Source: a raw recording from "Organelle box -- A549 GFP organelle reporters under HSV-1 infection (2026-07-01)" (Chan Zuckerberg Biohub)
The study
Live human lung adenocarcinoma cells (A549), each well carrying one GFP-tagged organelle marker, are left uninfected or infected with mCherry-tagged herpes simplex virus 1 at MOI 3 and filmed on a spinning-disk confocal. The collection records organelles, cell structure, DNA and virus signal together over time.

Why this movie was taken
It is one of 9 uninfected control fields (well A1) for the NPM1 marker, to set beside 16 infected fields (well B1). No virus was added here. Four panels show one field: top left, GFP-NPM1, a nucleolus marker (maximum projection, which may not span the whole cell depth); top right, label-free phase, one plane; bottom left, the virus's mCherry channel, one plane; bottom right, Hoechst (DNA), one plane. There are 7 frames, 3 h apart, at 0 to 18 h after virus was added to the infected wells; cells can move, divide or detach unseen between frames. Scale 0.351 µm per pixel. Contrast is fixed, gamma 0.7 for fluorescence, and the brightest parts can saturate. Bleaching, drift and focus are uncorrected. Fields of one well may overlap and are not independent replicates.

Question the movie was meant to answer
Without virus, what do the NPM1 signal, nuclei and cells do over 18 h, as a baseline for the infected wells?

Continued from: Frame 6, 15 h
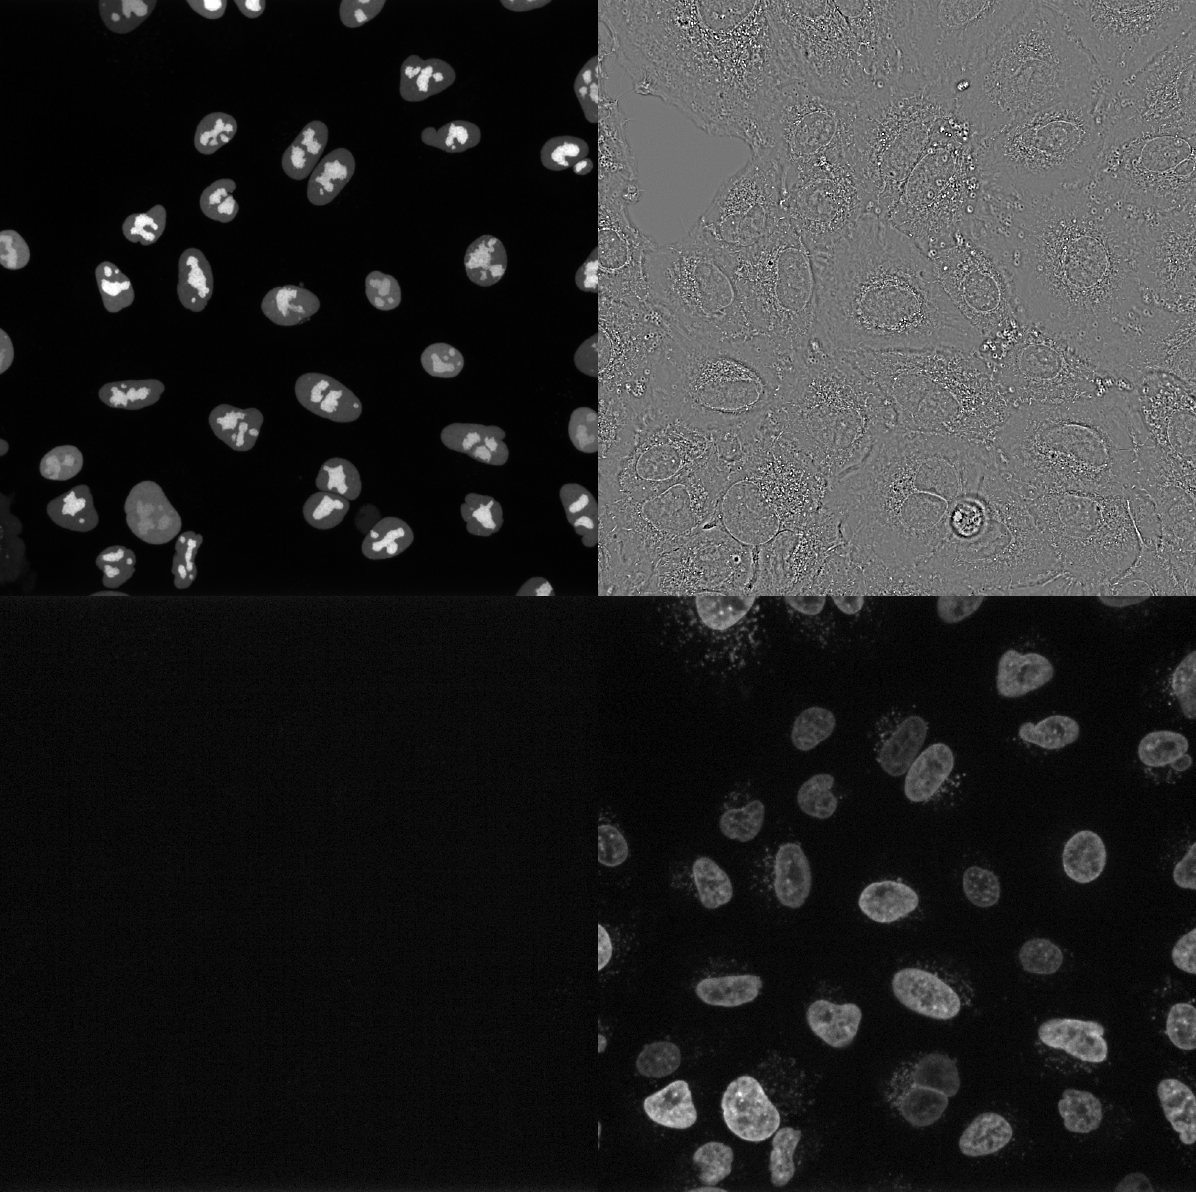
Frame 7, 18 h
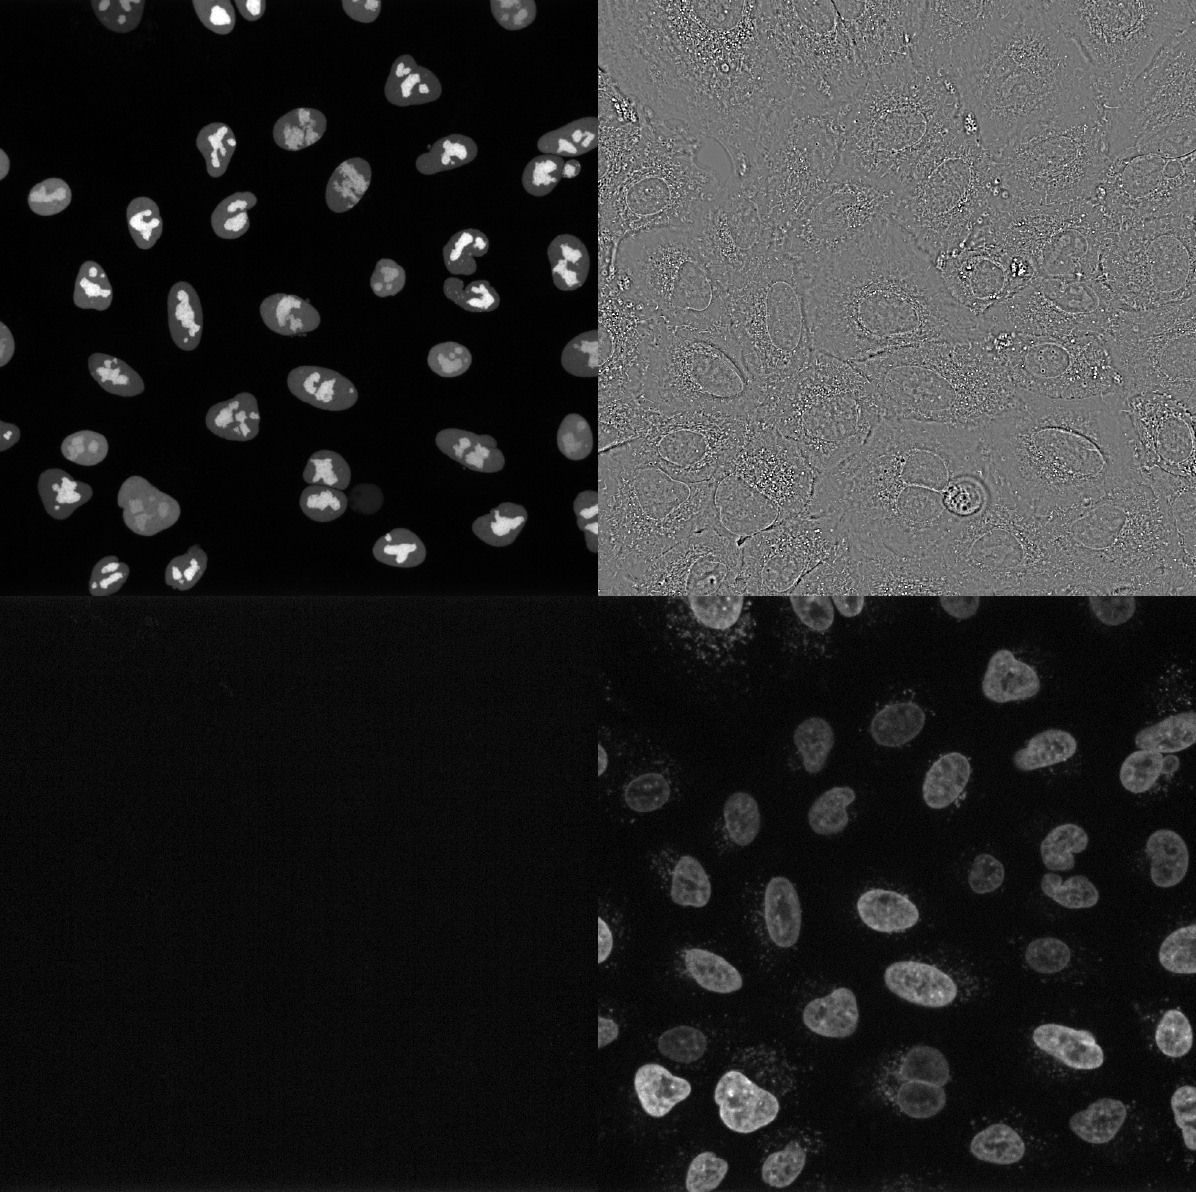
Two neighbouring cells may be preparing to divide. In both nuclei of the upper central pair the nucleoli have turned pale and frayed while the nucleoplasm has brightened by about a third to two fifths; total nuclear GFP is nearly unchanged and the nuclei are only 6 to 9% larger, so NPM1 has shifted from nucleoli to nucleoplasm rather than been lost or thinned by flattening. NPM1 is known to leave nucleolar chromatin very early in prophase (PMC8823707), so late G2 or early prophase is likely, though stress is possible. The nuclei have also separated from about 13 to 26 µm, consistent with two cells, perhaps sisters changing in step.

Another cell has probably divided and already rebuilt its nucleoli: the nucleus right of centre that showed the same fraying at 15 h is replaced by two smaller, deeply indented ones about 17 µm apart. Bright NPM1 nucleoli with a few small foci and no cytoplasmic haze suggest late nucleolar reassembly, again with mitosis unseen between frames.

Earlier daughters have smoother nuclei, fitting continued recovery, and the micronucleus persists. Cells have covered almost all of the upper-left gap. The death remnant stays beside the lower pair at about the same size. mCherry stays empty. The 18 h baseline therefore includes repeated divisions, nuclear reshaping, migration and one probable death, with NPM1 predominantly nucleolar outside mitosis and its margins.

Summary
These uninfected A549 cells keep making ribosomes while they crawl and divide. NPM1 gathers in the nucleolus's outer layer, where ribosomal subunits mature (known from other work), with a dimmer nucleoplasmic pool. Nucleoli change outline and bend with nuclei that lobe, smooth and re-indent over hours.

At 0 h the cells form loose patches with about a third of the field open; by 18 h they cover almost all of it. Roughly two dozen nuclei, counting those at the edges, become about forty, through division and probably immigration. I inferred about eight divisions: seven from one nucleus being replaced by two smaller ones (one by 3 h, four by 12 h, and one each by 15 and 18 h), and one by 9 h from a nucleus halving in area beside the field edge. No condensed chromosomes were in view; a GFP-filled, fibre-fringed cell at the edge at 12 h may be mitotic. NPM1 marks both sides of division. In at least two nuclei it shifted from paling nucleoli to nucleoplasm in the frame before they divided, and the upper central pair does the same at 18 h. Some new daughters had cytoplasmic NPM1 haze and scattered foci, which gave way within 3 h to compact nucleoli without haze. One cell with body-wide GFP collapsed by 6 h and probably became the round remnant seen from 9 h.

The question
The movie answers the question clearly for the overall pattern and partly for rates. Without virus, NPM1 stays predominantly nucleolar in most interphase cells at every time point, nuclei reshape but persist, and cells spread, migrate and divide (compare 0, 9 and 18 h). The mCherry channel stays empty throughout, so no virus-like signal or evident bleed-through appears here. The main baseline exceptions are cytoplasmic haze and scattered foci in probable daughters (9 and 12 h, resolved by the following frame), movement of NPM1 into the nucleoplasm in probable premitotic nuclei (9, 15 and 18 h), a few nuclei with persistently faint nucleoli, GFP-filled bodies cropped at the edges, and one probable death (3 to 9 h). Partial nucleoplasmic or cytoplasmic NPM1 is therefore not by itself a sign of infection. Sampling every 3 h misses mitoses, haze undercounts them, and this is one field. It cannot by itself show what infection changes.

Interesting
1. A small DNA-containing body with bright NPM1 stays near one nucleus from 6 to 18 h. It may be a micronucleus carrying rDNA with its own nucleolus. I am fairly confident it is a micronucleus, but not that it transcribes. Test: 3D imaging, rDNA FISH, UBF staining and a short EU pulse.

2. The death remnant stays close to the lower nuclear pair from 9 to 18 h, moving more than 10 µm between some frames, and keeps weak GFP and a width of about 10 to 11 µm. The neighbour may have engulfed it without yet digesting it. Confidence is low to moderate, because it could be resting on top. Test: z-stacks with a membrane dye, LAMP1 and a pH-sensitive reporter.

3. A large nucleus at the lower left, with bright Hoechst and faint nucleoli, persists for 18 h without dividing while its area rises from about 270 to 310 µm². Its total NPM1 signal is among the higher in the field, so low reporter expression does not explain the faint nucleoli; NPM1 is less concentrated there. It may be polyploid, arrested in G2, or have altered nucleoli. The persistence is clear; the cause is a guess. Test: integrated DNA content, cyclin B1 and p21 staining, endogenous NPM1 staining and longer tracking.

